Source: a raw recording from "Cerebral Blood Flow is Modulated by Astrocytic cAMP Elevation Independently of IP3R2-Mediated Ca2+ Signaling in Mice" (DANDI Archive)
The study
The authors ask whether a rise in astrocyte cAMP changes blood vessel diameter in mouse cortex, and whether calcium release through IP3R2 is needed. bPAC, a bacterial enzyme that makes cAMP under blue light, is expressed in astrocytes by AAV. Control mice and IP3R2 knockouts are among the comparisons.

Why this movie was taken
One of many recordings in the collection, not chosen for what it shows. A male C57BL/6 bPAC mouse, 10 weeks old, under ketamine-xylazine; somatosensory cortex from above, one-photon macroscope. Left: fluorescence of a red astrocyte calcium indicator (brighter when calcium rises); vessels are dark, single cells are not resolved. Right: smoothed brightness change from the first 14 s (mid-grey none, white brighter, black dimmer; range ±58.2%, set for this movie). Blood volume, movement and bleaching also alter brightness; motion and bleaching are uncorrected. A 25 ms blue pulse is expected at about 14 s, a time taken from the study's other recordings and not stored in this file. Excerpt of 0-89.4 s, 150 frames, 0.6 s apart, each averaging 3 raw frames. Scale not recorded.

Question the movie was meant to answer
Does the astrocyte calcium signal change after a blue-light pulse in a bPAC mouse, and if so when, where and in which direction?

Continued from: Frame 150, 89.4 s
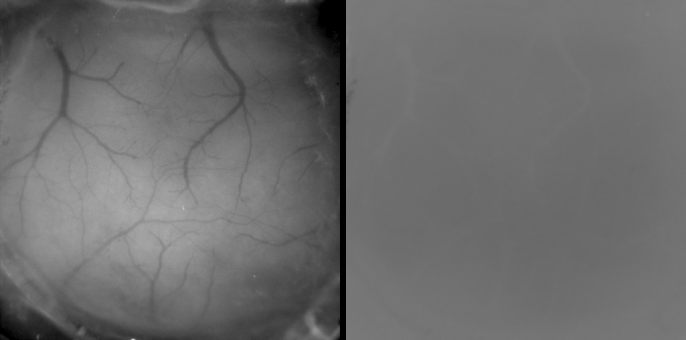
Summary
Astrocytes store calcium in the endoplasmic reticulum and normally release it through IP3 receptors. Here bPAC should let a blue pulse raise cAMP inside them directly. They stay at rest until 15.0 s, then calcium lifts faintly at 15.6 s and climbs steeply from 16.2 s. Cortex across the window responds largely in place, most strongly in the central and lower part; the outer cortex lags the core by only about half a second, without a visible travelling front. The core reaches about 50% above rest at 18.0 s and exceeds the map's 58% limit from 19.2 to 21.0 s, so its true peak is hidden. Most of the rest peaks at 20.4-21.0 s.

Clearance, probably by SERCA and membrane pumps, then dominates. The core falls to about 25% at 25.2 s, and most cortex is near rest by 28.8 s, the lower left flank last, at about 32 s. The signal then undershoots, to roughly 11-12% below rest in the core by 48 s. It eases to 8-9% by 68 s and ends at 9-10%. Lower calcium, more capillary blood or bleaching could contribute. No second release is seen. The large pial vessels change by no more than one or two percent during the rise; the left trunk and its branch end about 2-3% narrower, close to the limit of reading.

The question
Largely answered. The astrocyte calcium signal rises about one to two seconds after the expected pulse (15.6-16.2 s), across most of the window and strongest in central and lower cortex (18.0-20.4 s). It falls from 21.0 s and nears rest by 28.8 s. A direct light effect on the indicator is unlikely: the photoactivation known for one red indicator is immediate and halves within a second (PMC3586699), and two control mice given the same pulse show no rise. A repeat recording of this mouse rises by about 40% and two other bPAC mice by about 10-16%, all with the same sign and a similar onset.

That comparison supports bPAC as the cause, although the controls are different, female mice and the pulse time is not stored in this file. The later dip (30-89.4 s) is real as a brightness change but not established as lower calcium. IP3R2 as the route is not tested. Forskolin, which raises cAMP, also raises calcium in cultured astrocytes (PMC10706453), so a cAMP-to-calcium link has a precedent.

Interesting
First, the signal undershoots for about a minute. Steady fading takes only about 1% from the controls by 45 s and 3% by the end, so bleaching probably explains a minor part. Depleted stores or altered pumping could hold calcium low, or capillary blood volume could stay raised. The partial recovery at 59-66 s comes as several pial vessels narrow by one to two percent, which hints at blood but is a small, shared drift. Simultaneous haemoglobin reflectance imaging, a calcium-insensitive red reporter and a no-pulse bleaching control would separate these.

Second, response size and recovery time partly separate. The core leads the rise, yet the lower left flank, nearly as strong and peaking with the rest, takes about a second longer to fall by half and crosses rest two seconds later. This could reflect local differences in clearance or cAMP lifetime. The order is clear within this one recording, its meaning is not. Repeated pulses, light-dose mapping and a cAMP sensor would test it.

Third, the dip follows the rise: across the window, cortex that brightens more later dims more, and the bPAC recordings with larger rises also dip further. The dip may therefore follow local activation. Uneven indicator over a non-indicator background would make the same map, so confidence is moderate. Histology for both proteins, and varying the pulse to see whether rise and dip scale together, would test it.

